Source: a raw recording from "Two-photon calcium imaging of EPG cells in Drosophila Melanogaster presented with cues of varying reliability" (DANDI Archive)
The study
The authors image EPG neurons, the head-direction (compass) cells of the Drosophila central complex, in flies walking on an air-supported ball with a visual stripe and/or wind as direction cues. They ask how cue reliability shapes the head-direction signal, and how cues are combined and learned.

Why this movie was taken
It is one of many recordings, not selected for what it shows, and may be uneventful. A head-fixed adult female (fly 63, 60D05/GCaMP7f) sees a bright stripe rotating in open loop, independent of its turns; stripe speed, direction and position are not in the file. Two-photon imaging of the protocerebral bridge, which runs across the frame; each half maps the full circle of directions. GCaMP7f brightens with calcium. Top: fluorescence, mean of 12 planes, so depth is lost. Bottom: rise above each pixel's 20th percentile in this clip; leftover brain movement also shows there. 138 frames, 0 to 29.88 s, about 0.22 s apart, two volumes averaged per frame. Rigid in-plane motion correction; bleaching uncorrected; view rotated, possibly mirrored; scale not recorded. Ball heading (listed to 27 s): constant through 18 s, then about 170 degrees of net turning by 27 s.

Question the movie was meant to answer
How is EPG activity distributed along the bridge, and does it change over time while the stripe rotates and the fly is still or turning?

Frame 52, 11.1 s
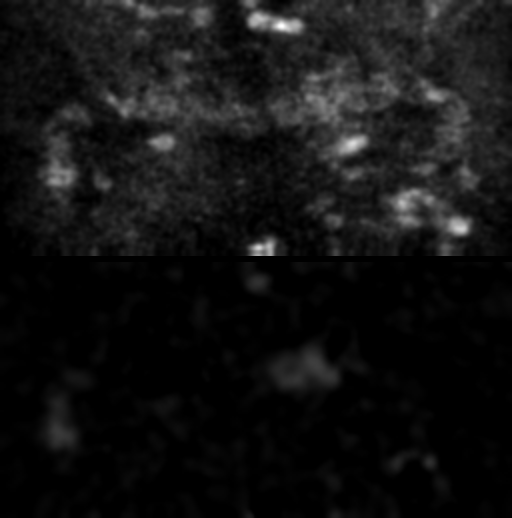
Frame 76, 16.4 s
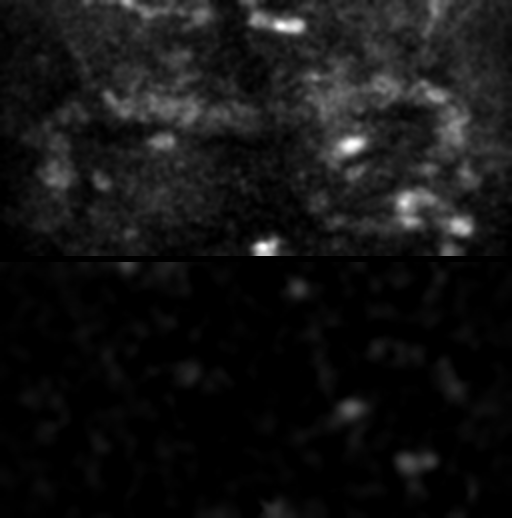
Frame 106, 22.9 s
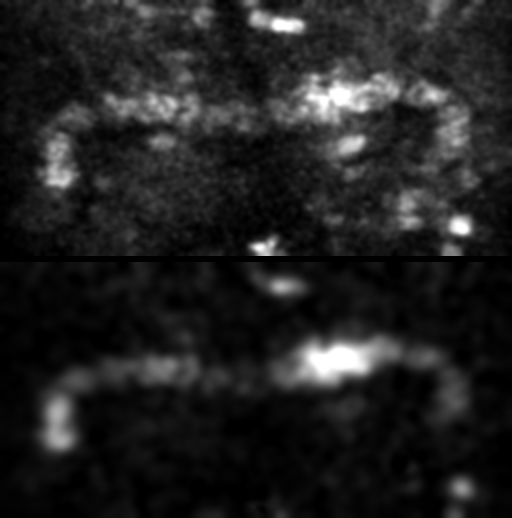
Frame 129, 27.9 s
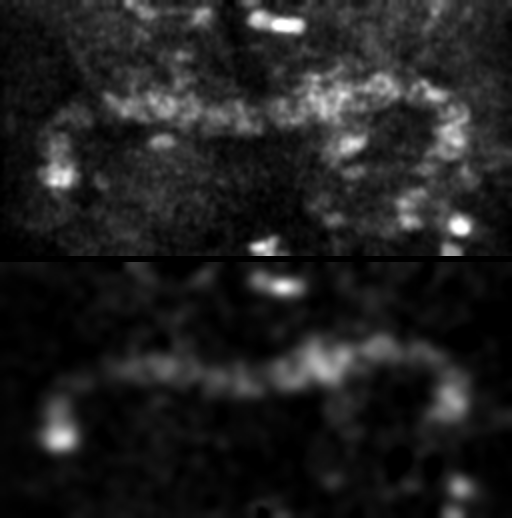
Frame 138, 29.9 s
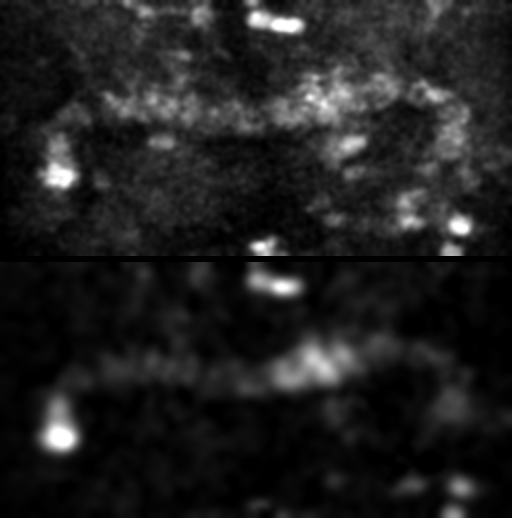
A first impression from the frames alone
EPG response strength jumps several-fold at turning onset without any change in lap phase or period. Seen: at 18.8 s the bump is barely above baseline. By 19.6 s the matched patches are strong, and the kymograph pulse beginning near 19.1 s is far brighter than the ten before it, yet arrives on the same roughly 1.9 s beat. Supplied heading: only a few degrees of net turning have occurred by then, after constant heading through 18 s. Known from other flies: bump amplitude rises with turning, and dopamine neurons active during turns can enlarge it (PMC9729112). Inference: a behavioural-state signal multiplies EPG excitability or visual drive without moving the compass, so gain and position are set separately. Whether gain rises just before or with the movement is open, since only net heading is available and forward walking is not.

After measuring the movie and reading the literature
Fly compass brightens threefold when turning starts
In one fly whose heading had been constant, the compass cells weakly followed what is inferred to be a bright bar circling it, and around the time the fly began to turn they followed it about three times more strongly on almost the same beat, which matches an effect of turning already published for these cells.

Not testable here: dopamine, forward walking, true depth shifts and stripe position. What follows is amplitude and timing only.

In this clip the compass bump circles the bridge every 1.9 s, an apparent 189 deg/s. Four other open-loop clips give 62-93 deg/s, all 3-5% above listed protocol speeds of 180, 60 and 90, so capture by the stripe is a well-supported inference.

Until 18.8 s heading is constant and the bump is weak, apart from a brighter first second. From 18.97 to 19.63 s bridge dF/F rises from 0.21 to 0.69, the clip's largest step. Heading is -4 deg at 19 s and -45 at 20 s, so order of events is unresolved. Peak dF/F grows 3.6x, lap modulation 2.8x, mean fluorescence 1.6x; troughs rise too, so "multiplies" is approximate. Period is unchanged. Phase nearly holds: the middle patches arrive about 0.1 s, or 25 deg, later, the others less; it then stays steady while the fly turns about 100 deg.

Could processing make this? Averaging 12 planes loses depth, so a focus shift cannot be excluded. Three structures stayed within 5%, but others rose up to 23%; none reaches the bridge's rise. The baseline-subtracted panel exaggerates contrast; linearised fluorescence shows the step anyway. Two-volume averaging limits timing to 0.22 s. The clip starts with the recording and was not selected for this event.

Repeats: 5 of 5 other movies are brighter with turning, 3 strongly. In the same fly, 052 steps at 9.6 s with its turn onset; 048 rises gradually around 11.6 s, its reference spots also rise and its period drifts from 5.73 to 5.88 s. Fly 43 in closed-loop wind rises with a turn and fades over 8 s. Flies 64 and 68 change only 1.2-1.5x. Overall strong in 4 of 6 movies, 2 of 4 flies. Amplitude stays high in seconds with little net turning, suggesting a state, yet correlations with net speed are positive in all three same-fly clips, none significant.

The readable source text does not report this; Extended Data Fig. 7 was not available. The underlying effect is published: EPG amplitude rises with turning speed (PMC5440168), and PMC9729112 confirms this and ties it to ExR2 dopamine neurons. The observation is real and mostly as described: a clear single-bout example of known movement modulation. What remains new is descriptive, its abruptness here and the near-constant phase.

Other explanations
1. Brain shift in depth at movement onset (about 8% as main cause). For: walking moves the brain, depth is lost in the 12-plane mean, some background rises 11-14%, one spot rises 23%, and in 048 reference structures rose 14-16%. Against: in the main clip three structures stay within 5%, in-plane shift is small, and the increase alternates with bump phase. No reference channel, so not excluded as a contributor.

2. Stripe brightness or contrast change at 19 s (about 2%). For: stimulus not in the file. Against: the same-fly clips step at about 9.6, 11.6 and 19.2 s, each near its own turn onset, and the Methods give a constant bright stripe.

3. Forward walking or general arousal rather than turning (about 40% as the effective variable, inside the leading explanation). For: in 7 of 7 low-net-turn (<10 deg/s) seconds of the same-fly clips after onset, dF/F stays 0.85-0.94 against 0.17-0.25 at rest. Against: rho with net speed is positive in all three (0.39, 0.48, 0.31), though none significant at 0.05.

4. Self-motion input strengthening the bump (about 25% as a contributor). For: EPG amplitude grows with turning speed (PMC5440168). Against as sole cause: amplitude stays high in low-net-turn seconds.

5. The roughly 0.1 s lag reflects indicator kinetics or sampling, or a small real shift of the bump. Cannot be separated here.

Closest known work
Nearest: PMC9729112 (opened). EPG bump amplitude correlates with rotational speed in an experiment that includes an open-loop rotating cue block, stated to confirm earlier reports; ExR2 activation enlarges EPG visual responses and bump amplitude, and ExR2 hyperpolarisation nearly removes the correlation. Same: cells, indicator, direction of effect, moving visual cue. Differs: ellipsoid body, binned speed averages, no single-bout onset or lap phase in the passages read. Left as new: only the single-bout description of abruptness and near-constant phase.

PMC5440168 (opened): EPG bump amplitude, but not width, varies with angular velocity; binned, no open-loop capture in the passages read.

PMC12321575 (opened): source; amplitude by cue and learning.

PMC12724720 (opened): ellipsoid-body neuromodulators track locomotion and head direction; different signal.

Seelig and Jayaraman 2015 and Green 2017, cited there for the same correlation, could not be opened under the ids tried; leads only.

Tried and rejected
A per-half Fourier phase unwrapping gave meaningless periods (2.1-6.5 s) because of uneven halves and brightness and few frames per lap; replaced by harmonic fits by ROI, lap and pool. Considered and judged unlikely as the main cause: focus or motion, clipping, repeated frames, stimulus change. Graded speed coding within movement: positive but not significant (rho 0.31-0.48), so neither shown nor excluded. Spots that rise slowly after onset were not used as stable references because they may be EPG somata; that choice was made after seeing the traces, so all eight ratios are listed.

